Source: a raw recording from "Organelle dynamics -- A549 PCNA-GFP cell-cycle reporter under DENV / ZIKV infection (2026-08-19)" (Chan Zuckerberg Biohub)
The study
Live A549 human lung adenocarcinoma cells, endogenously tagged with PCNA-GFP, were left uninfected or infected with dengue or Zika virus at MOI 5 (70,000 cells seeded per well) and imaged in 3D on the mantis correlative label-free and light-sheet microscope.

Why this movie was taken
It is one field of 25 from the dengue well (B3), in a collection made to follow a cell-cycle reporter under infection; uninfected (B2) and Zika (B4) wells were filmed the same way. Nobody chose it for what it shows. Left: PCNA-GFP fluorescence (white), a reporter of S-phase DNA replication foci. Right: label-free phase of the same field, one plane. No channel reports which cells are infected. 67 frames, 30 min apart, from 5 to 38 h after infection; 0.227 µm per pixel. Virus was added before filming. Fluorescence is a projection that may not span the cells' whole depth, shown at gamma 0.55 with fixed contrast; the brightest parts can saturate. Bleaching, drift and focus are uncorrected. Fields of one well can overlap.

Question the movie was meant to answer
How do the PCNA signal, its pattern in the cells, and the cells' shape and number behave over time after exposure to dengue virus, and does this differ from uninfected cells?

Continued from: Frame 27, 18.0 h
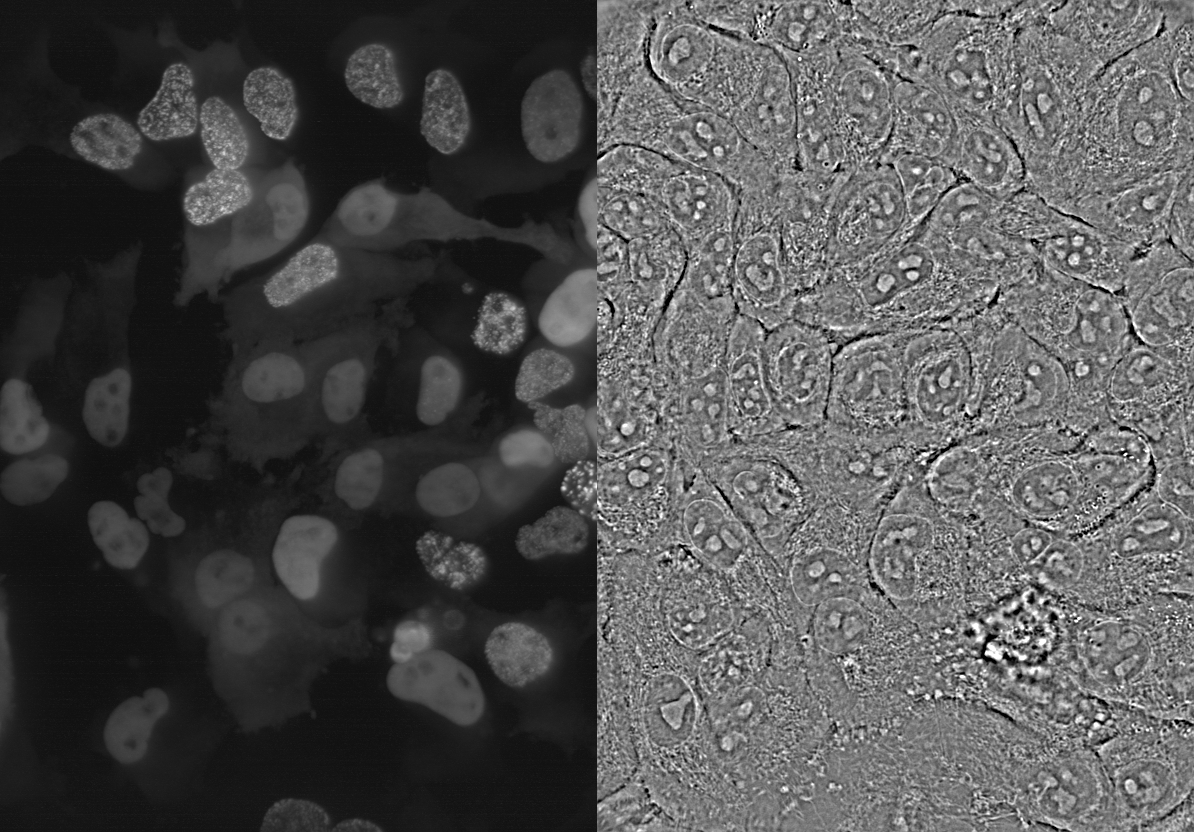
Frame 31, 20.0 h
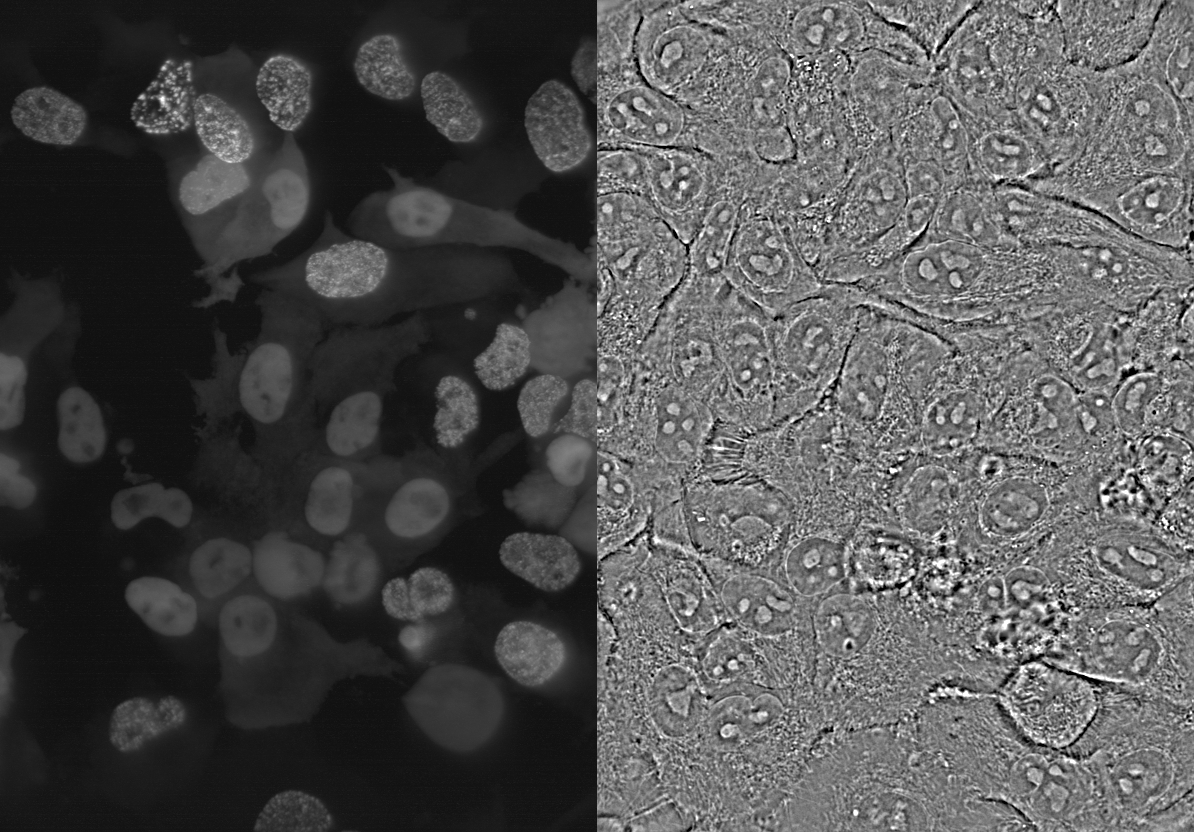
The G2 cells now enter mitosis one after another, but at least one comes out of it abnormally. The bean-shaped cell rounds by 19.5 h, its PCNA dispersed, and is two blebbing bodies by 20.0 h. The right-edge cell disperses its PCNA by 19.0 h and rounds, then blebs and flattens by 20.0 h with PCNA still throughout it. The survivor beside the dead cell rounds by 20.0 h. Their G2s lasted about 3, 2 and 3 h, so these cells show no G2 arrest.

S entry continues: the lower of the two sister nuclei right of centre gains foci by 18.5 h, about 8 h after its birth, and the lobed lower-left one by 19.0 h. The large upper-right nucleus, in S since 11.0 h, almost loses its fine pattern at 17.5 to 18.0 h and recovers it by 18.5 h, so replication may have slowed, though focus could contribute. Several recent entrants start with coarse patches that become finer, so coarseness alone does not mark late S; clusters that grow and then vanish do. Near the top, one nucleus loses its foci by 19.0 h while its neighbour condenses into bright clusters.

A second cell probably dies: right of centre, a blebbing body with diffuse PCNA and granular phase persists from 18.5 h without rebuilding a nucleus, though a failed mitosis is possible. Its infection status is unknown.

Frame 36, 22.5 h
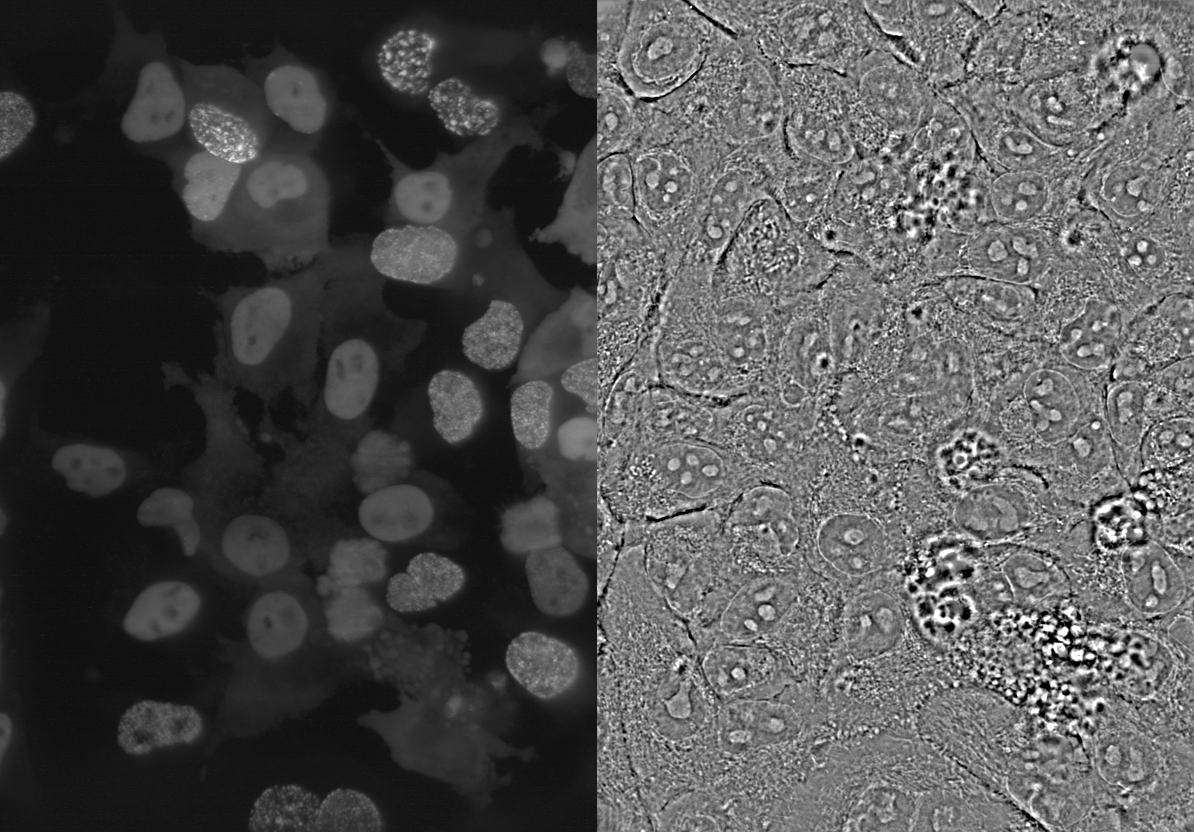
Death spreads through the population, and cells leaving mitosis begin to fail to gather PCNA into their nuclei. At the right edge, the cell that rounded at 19.0 h is spread again by 21.0 h with nucleoli visible in phase, yet at 22.5 h its PCNA still fills the whole cell. The survivor beside the old dead cell turns lobed and blebbing at 20.5 h and leaves granular debris, but part of it respreads as a ruffled sheet full of dispersed PCNA. Mitotic slippage, a leaky envelope or poor import could explain both.

Other cells die. At the upper right, a large S-phase nucleus, still finely patterned after 9 h of S, loses its outline by 20.5 h and breaks into small bodies. Below centre, a smooth nucleus shrinks by 20.5 h and is a dim, fragmented body by 21.0 h. The bean-shaped cell's two halves turn granular by 20.5 h and never refill nuclei, so both probably die. A vesiculated heap near the top lacks clear matching PCNA, suggesting a cell without detectable reporter may also be dying.

Near the top, two nuclei clear their late-S clusters, by 21.0 and 22.5 h, while two neighbours coarsen. At the right, a nucleus loses fine foci by 21.5 h without obvious clusters, perhaps halting replication. The timing could fit dengue cytopathic effect, but crowding, phototoxicity and mitotic errors remain possible without infection labels.

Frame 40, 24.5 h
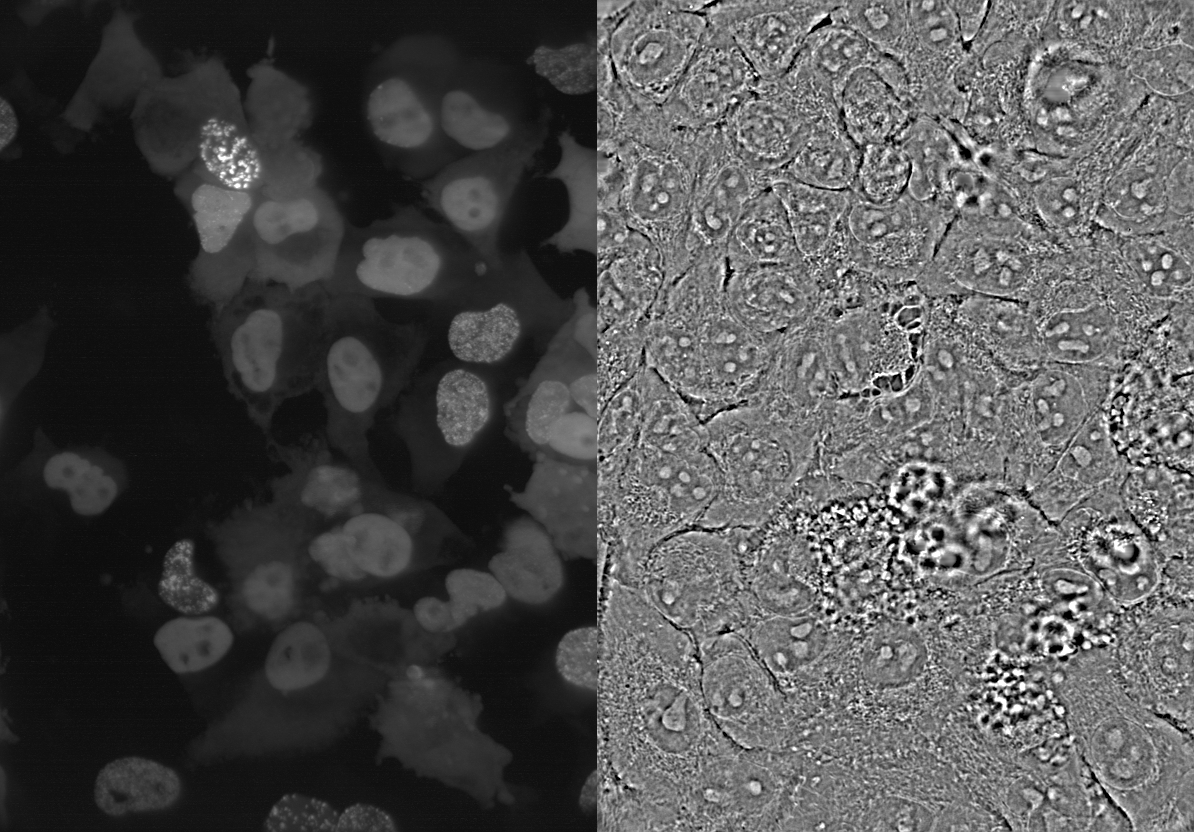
Division and death now run side by side. Near the top, one smooth nucleus disperses its PCNA by 23.0 h and the cell is round by 23.5 h. A second does so by 24.0 h and is two stacked round cells at 24.5 h. These are the nuclei that cleared their clusters by 21.0 and 22.5 h, so their G2s were about 2 and 1.5 h. The first has flattened by 24.5 h with PCNA still spread through it, another slow or failed return to the nucleus. The two upper-right nuclei lose their late-S clusters by 23.5 and 24.0 h, while the patterned nucleus near the dividing cells condenses into its largest clusters. S entry also persists: the curved nucleus at the left gains foci by 23.5 h.

Patterns are less stable elsewhere. The triangular nucleus beside the clustered one regains a speckled pattern at 23.0 to 23.5 h, then smooths again by 24.0 h. The large oval nucleus by 23.0 h and the bilobed one beside the debris by 24.5 h lose fine foci without a visible coarse stage. Replication may have halted, but 30-min sampling could miss a brief late stage.

Below centre, a smooth nucleus, a daughter of the slow large cell, shrinks and blurs at 24.5 h as its surroundings turn granular, probably another death. Granularity also appears at the right edge. Dengue remains only one possible cause.

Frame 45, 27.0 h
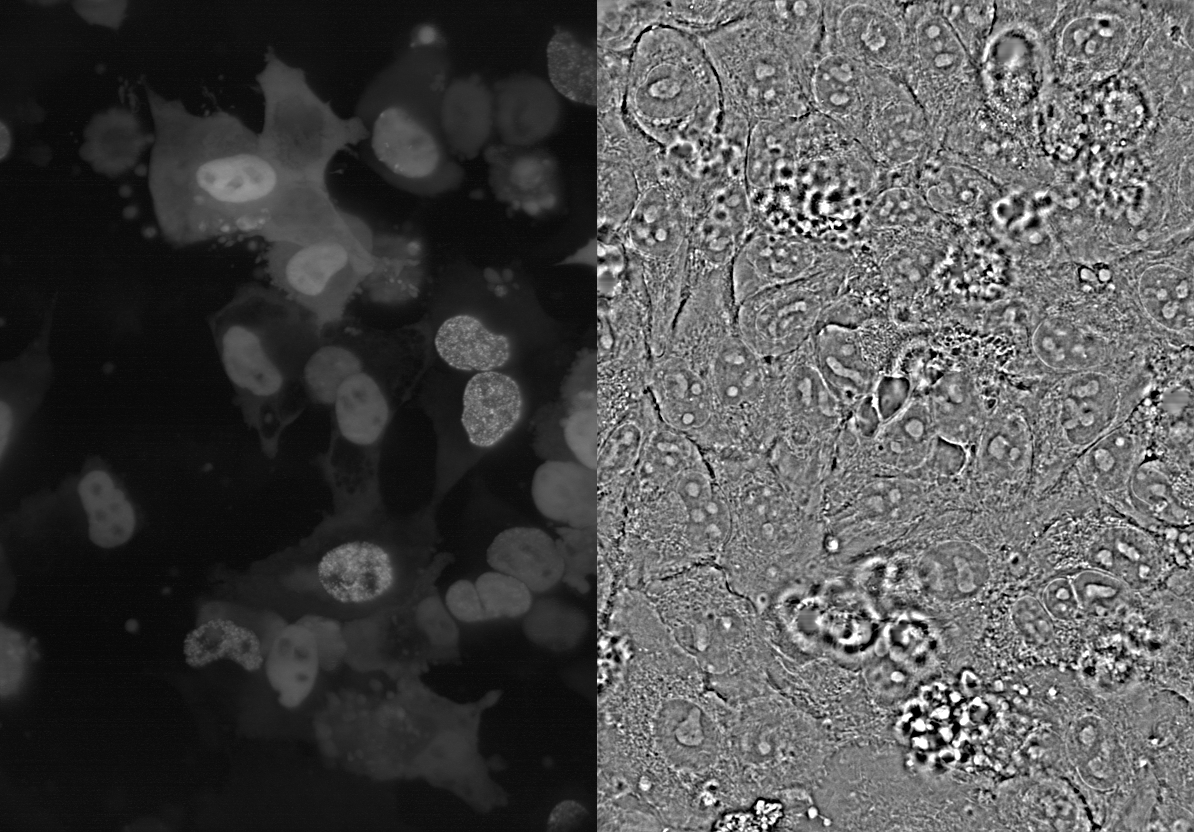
Death now outpaces division here, striking cells in several cycle stages. Near the top, the large oval nucleus that lost its foci earlier regains a fine pattern at 25.0 h, smooths again, and is gone by 26.0 h, leaving shredded cell edges. The triangular nucleus becomes speckled once more at 25.5 h and breaks into round bodies within 30 min, as expected in apoptosis. Such brief speckling could be new replication, PCNA recruited to damaged DNA, or early chromatin collapse. A patterned right-edge nucleus is lost to blebs by 25.0 h. Below centre, the shrinking cell collapses and its sister shrinks by 25.0 h; neither had shown foci since their birth at 14.5 h, so they probably died in G1.

Survivors still cycle. The most clustered nucleus finishes S by 25.5 h, one below centre gains foci then, and the two sisters right of centre keep theirs. An upper-right nucleus dims and rounds at 26.5 h; two dim round bodies follow by 27.0 h, probably daughters, while a nearby smooth nucleus fragments. The cells that divided near the top at 23 to 24.5 h have flattened, with nucleoli in phase, but keep PCNA throughout, and one of them blebs apart from 26.5 h.

Clustered deaths around 25 h fit a dengue effect better than isolated ones did, but remain unattributable without infection labels.

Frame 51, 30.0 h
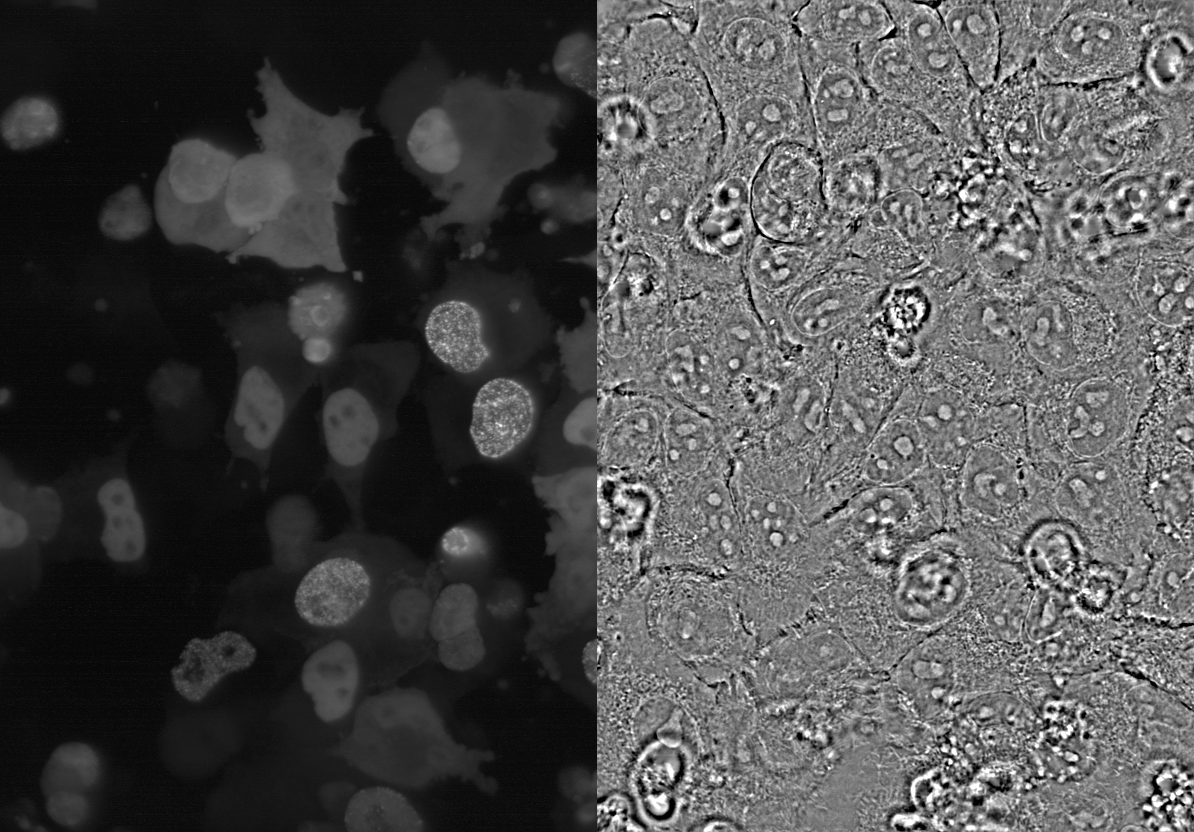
The cells still divide, but further deaths follow, and PCNA fails to regain nuclear enrichment in several survivors. Near the top, the brightest smooth nucleus disperses its PCNA by 28.5 h, about 3 h after its S phase ended, when a dark band marks chromosomes excluding it, and is two round daughters by 29.0 h. Neither G2 nor mitosis is prolonged in this cell. Just below, a smooth nucleus shrinks at 28.0 h as its cell frays and blebs, leaving a granular ball by 30.0 h, probably apoptosis outside S phase. A right-side cell collapses similarly by 28.0 h.

The two dim upper-right daughters flatten into spread cytoplasm by 27.5 to 28.0 h, so they are live cells rather than debris, yet no PCNA-rich nuclei follow by 30.0 h. The spiky cell beside the dividing pair, left from the 23 to 24.5 h divisions, has kept PCNA dispersed for about 6 h. A leaky nuclear envelope, failed import or abnormal mitotic exit could explain this.

Replication persists: the sister nuclei right of centre keep their foci, the lower one's brightening. They have been in S for over 11 h without reaching late clusters. The nucleus below centre becomes finer, as in earlier recent entrants. Dengue's role remains unresolved.

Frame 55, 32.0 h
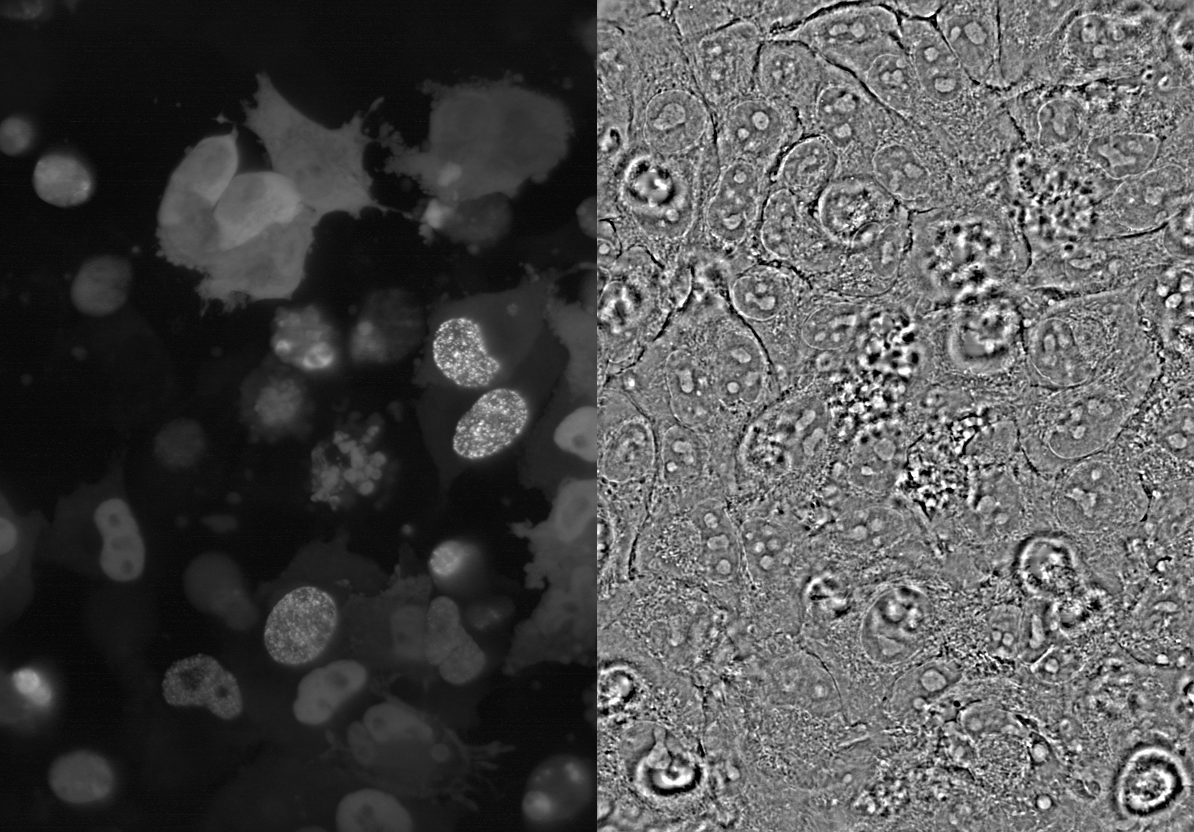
Two neighbouring cells die almost in step, while the remaining S-phase cells keep replicating. In the centre, two nuclei hold smooth PCNA with clear nucleoli through 30.5 h. By 31.0 h both shrink, and their thin cytoplasm retracts and blebs. The right-hand one is a cluster of small bodies by 31.5 h, and both are granular heaps in phase, as expected in apoptosis. They are sisters, born from the central division at 16.5 h, and showed no foci in the 14 h since, so they probably died in a prolonged G1. Shared inheritance or a shared local insult could set the timing. Another cell at the upper right, in G2 by its history, breaks up from 31.0 h.

The two daughters born by 29.0 h flatten, but their PCNA stays dispersed 3 h later. Some earlier pairs refilled nuclei within 30 to 60 min, though the 9.0 h division took about 4 h. The spread cell beside them shows faint nucleolar voids, suggesting a nucleus that does not concentrate PCNA. In Huh7 cells dengue lowers Nup153, Nup98 and Nup62 by 24 h, with its NS2B3 protease implicated [PMC7354628], but abnormal mitotic exit or a leaky envelope could also explain this.

At the top, a cell without detectable PCNA-GFP rounds at 31.0 h and has probably divided by 31.5 h. The paired sister nuclei's foci coarsen together, consistent with progress towards later S phase.

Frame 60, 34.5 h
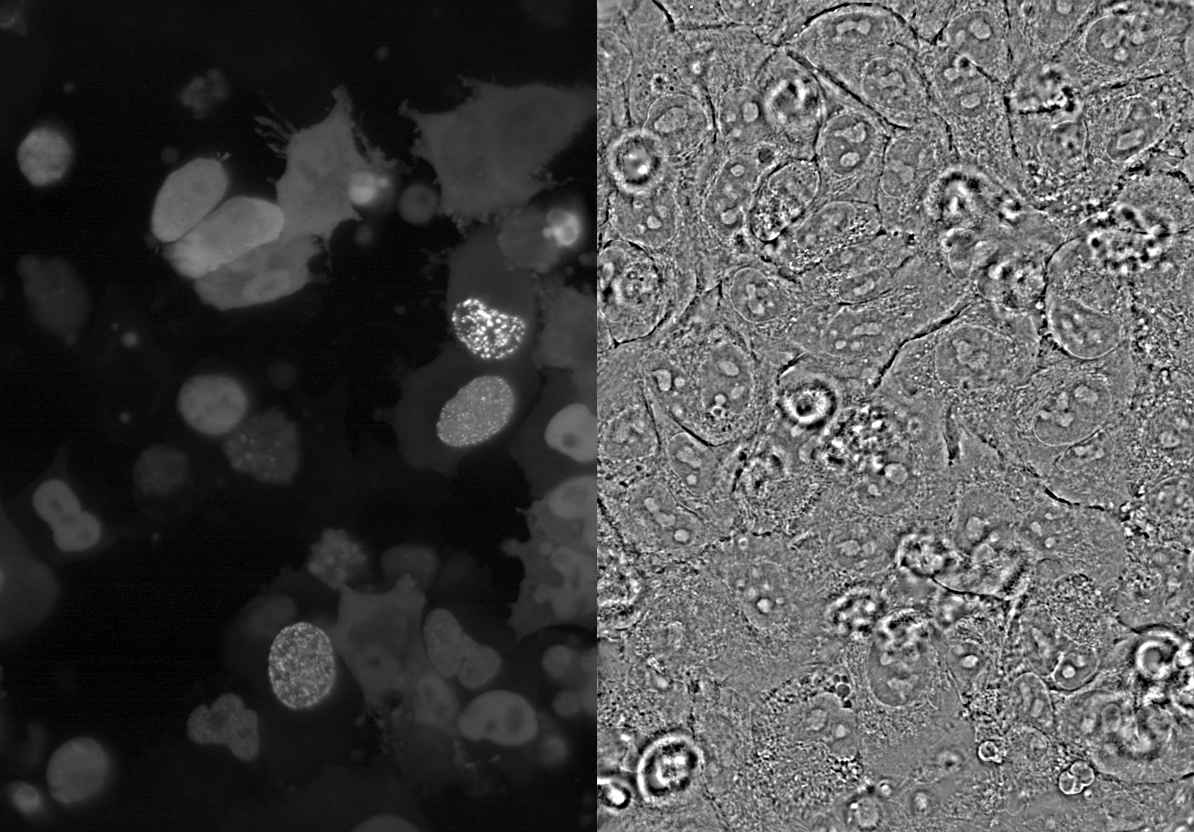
The paired sister nuclei follow different patterns in S phase. The upper one condenses its foci step by step into its largest, brightest clusters by 34.5 h, as expected in late S. The lower one loses its coarser pattern from 32.5 h and is left with small spots on a brighter diffuse pool, so clamp is probably being unloaded. It could be nearing S exit, slowing replication, or still copying at finer sites. They entered S about 1.5 h apart, at 17.0 and 18.5 h, so both have now been replicating for 16 h or more, against about 11.5 h for a cell followed through S earlier. The nucleus below centre keeps its foci, while the lobed one at the lower left dims and loses most of its pattern without a coarse stage, possibly a stalled S phase.

Spread cells with dispersed PCNA persist near the top. Another appears beside the below-centre nucleus by 33.0 to 33.5 h, when a dim interphase nucleus loses its contrast against brightening cytoplasm without the cell rounding first. That case points to a failing nuclear barrier or import rather than an abnormal mitosis. The central corpses consolidate into rounded bodies. No PCNA-visible cell clearly divides, and no intact fluorescent nucleus clearly breaks up, so both deaths and divisions appear to slow here. Dengue's part remains unresolved.

